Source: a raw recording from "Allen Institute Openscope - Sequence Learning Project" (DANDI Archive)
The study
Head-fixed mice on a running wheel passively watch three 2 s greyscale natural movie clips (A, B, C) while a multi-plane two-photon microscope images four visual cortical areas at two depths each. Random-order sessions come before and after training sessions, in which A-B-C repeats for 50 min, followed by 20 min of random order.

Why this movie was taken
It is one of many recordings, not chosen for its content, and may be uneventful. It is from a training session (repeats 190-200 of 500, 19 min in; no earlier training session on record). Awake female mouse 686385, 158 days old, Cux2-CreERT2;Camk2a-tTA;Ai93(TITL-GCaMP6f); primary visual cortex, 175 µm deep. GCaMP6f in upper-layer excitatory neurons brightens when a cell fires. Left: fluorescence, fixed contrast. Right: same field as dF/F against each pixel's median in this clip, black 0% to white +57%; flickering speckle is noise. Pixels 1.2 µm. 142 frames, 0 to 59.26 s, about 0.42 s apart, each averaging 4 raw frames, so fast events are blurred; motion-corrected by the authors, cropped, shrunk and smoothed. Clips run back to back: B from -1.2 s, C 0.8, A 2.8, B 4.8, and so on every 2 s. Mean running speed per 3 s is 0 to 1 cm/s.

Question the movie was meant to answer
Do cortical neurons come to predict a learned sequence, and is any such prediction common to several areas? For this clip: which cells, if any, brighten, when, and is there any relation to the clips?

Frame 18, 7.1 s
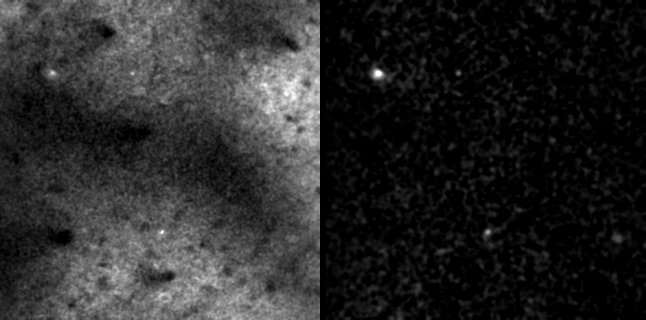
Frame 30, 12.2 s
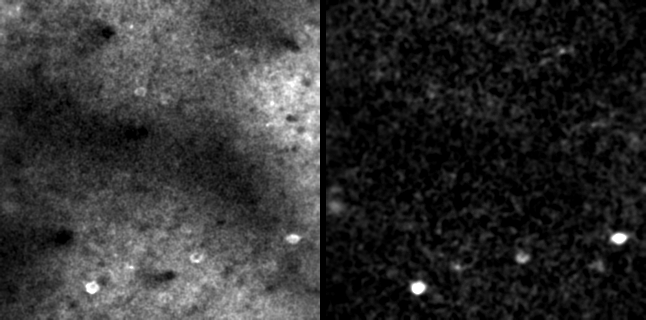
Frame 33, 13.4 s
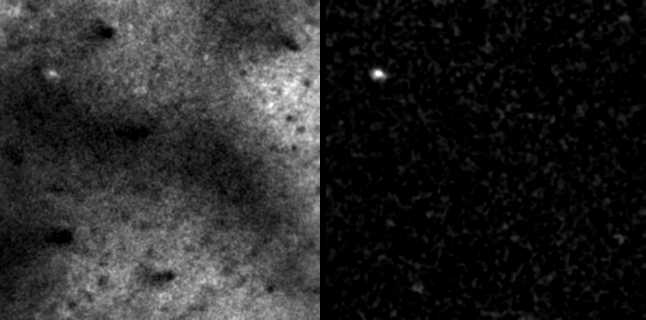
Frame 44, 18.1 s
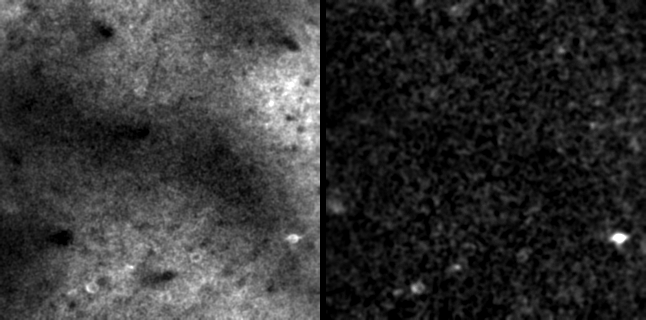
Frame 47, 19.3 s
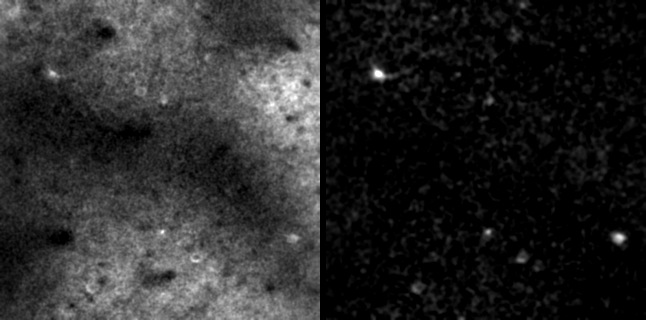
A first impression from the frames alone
Part of the late-B group drops out within a minute while the edge cell keeps firing. Seen: the lower-left soma saturates in late B at 6.3, 12.2 and 18.5 s, is weak at 24.4 and 30.3 s, and is then near background. Its A response still saturates until 39.5 s, is absent at 44.8 to 46.8 s, returns at 51.3 s and is absent again after 56.8 s. A lower-central ring soma, bright at 12.2 s and weaker at 18.1 to 19.3 s, is also missing from the later late-B frames shown. The upper-left cell's extra B firing is noted only at 5.5 and 11.6 s. Inference: several cells lost B responses at about the same time, so this may be an ensemble change and not a single-input change as the summary proposed. Another reading is that the lower-left cell's excitability falls overall, so its weaker B drive goes subthreshold first and its A drive then becomes probabilistic. The edge cell and the neuropil rise argue against a general loss of drive.

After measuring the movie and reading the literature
One neuron drops one of two movie responses
In one minute of a repeating movie sequence, one mouse visual-cortex neuron that answered two of the clips stopped answering the second and later skipped the first twice, while the neighbour said to keep firing also faded, so a coordinated group dropout is not shown and the cause is untested.

The mechanism is untested: pupil, spikes and the other repeats were unavailable, and the test of repeat-by-repeat shared gain came out negative.

What is seen is one neuron. The lower-left soma answers clip A and the late part of clip B. B is strong in the first 3 of 9 complete clips, weak in 2 and absent in 4; A is present in 8 of 10, with skips at 44.8 and 56.9 s. Unsubtracted counts show the same loss, and the strong A and B footprints coincide. This part of the first reader's observation is right.

The group account is not. The ring soma has 2 large events in 9 late-B clips, too few to call lost. The edge cell, offered as the neighbour that keeps firing, fades from 0.86 to 0.13. The neuropil rise does persist in 9 of 9, but the edge cell cannot argue against a general loss of drive.

Across the field 13 of 17 recurrent responses trend down; without the three named cells 9 of 13 do (p 0.03). Against a common cause, residual fluctuations are uncorrelated between cells, and strong drops (1 of 17) are no more frequent than after shuffling. I therefore favour, at about 0.4, a partly shared slow fade plus cell-specific unreliability, with B nearer threshold than A. B was the smaller response by area, and the halos co-vary. The fit is imperfect. A remains strong in the quietest cycle and fails in the next, when events recover, and a second two-field cell does not lose its weak field first. An input-specific change (0.20) or plain independent unreliability (0.25) remains possible.

Lateral motion is small. Slow axial drift could add to a monotonic shared fade, but cannot remove B and leave A in one soma. The display ceiling conceals early changes in A. A 59 s excerpt could make waxing and waning look like loss.

In other training movies, strong early/late changes exceed shuffling in 1 of 3, the same mouse nine days later, where 7 of 8 are rises. No clear copy of the one-field loss was found and the cell was not matched.

The record is silent and no source paper was found. Nearest is PMC10849505, slow within-session drift in V1 layer 2/3 under sequence exposure; PMC8397750 shows separate variation of a neuron's episodes over weeks. What is left is one cell's unequal loss within a minute: a modest case of a known kind.

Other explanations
1. Independent cell-by-cell unreliability, any shared trend being incidental. About 0.25. For: no detrended co-variation; strong drops in the main clip no more frequent than shuffles (1 of 17, p 0.70). Against: 13 of 17 negative trends; 9 of 13 without named cells, p 0.03, though this is one time course and the test was chosen after seeing the cells.
2. Input-specific change of the lower-left B field. About 0.20. For: step after the third B, A near full. Against: A later skips, A and B halos co-vary. Could not be tested without spikes.
3. Coordinated late-B ensemble loss. About 0.05. For: lower-left and edge B both fall; ring's two events stop. Against: edge is gradual; ring is 2 of 9; neuropil late-B rise persists in 9 of 9.
4. Axial drift or bleaching as the main cause. About 0.10. For: monotonic texture decorrelation (0.983 to 0.977), lower-left resting contrast 0.995 to 0.968; a slow drift could also yield a shared monotonic trend. Against: A 0.64 in the same soma after B is gone; three visible resting rings keep contrast; lateral shift <=0.2 px.
5. Display ceiling: explains the apparent constancy of A, not the loss of B.

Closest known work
Nearest: PMC10849505 (opened), two-photon V1 layer 2/3 with a trained ABCD sequence; slow continuous drift across a 30-minute session, with bleaching, repetition suppression, adaptation and arousal named as possible causes. Same: sequence exposure, upper-layer V1, within-session change. Differs: gratings, population vectors, no two-field cell. What is left as new is one cell's unequal loss of two movie fields within a minute.
PMC8397750 (opened): rates of a neuron's movie episodes vary separately across weeks with stable timing. Differs: weeks.
PMC9481246 (opened): pupil and running state change movie-response similarity between blocks more than an hour apart.
PMC4534383 (opened): V1 shared variability as multiplicative gain plus additive offset.
PMC9731438 (opened): cites minute-scale drift; its within-session decoder was at chance.
PMC8397766 (opened): movie-response drift across sessions.
Deitch et al. 2021 is cited by these; not opened.

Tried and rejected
Rejected: edge cell as a stable control; two somata giving strong A and B; loss of neuropil late-B rise; uniform repeat-by-repeat gain; weaker field always lost first (fails in x245,y53).
Could not run: full 500 repeats, spike inference, pupil, same cell on another day.
Against my reading, also: slow-structure lag-1 test p 0.08 in the main clip; strong-drop count at chance in the main clip.
Earlier trend p values (0.0005 and <0.0005) included the named cells, and the 0.008 without them treated cells as independent; the shared-order value is 0.03. A check kept one response per cell (15); a check allowed two (17).
Raw-data handling: the lower-left B loss persists in unsubtracted counts, so the median baseline, annulus and right-panel dF/F did not make it. Four-frame averaging (0.42 s) and smoothing can shave brief peaks but not remove B in 4 of 9 clips. The display ceiling hides early change in A. The 59 s excerpt could turn a random waxing and waning into an apparent loss; this cannot be excluded.

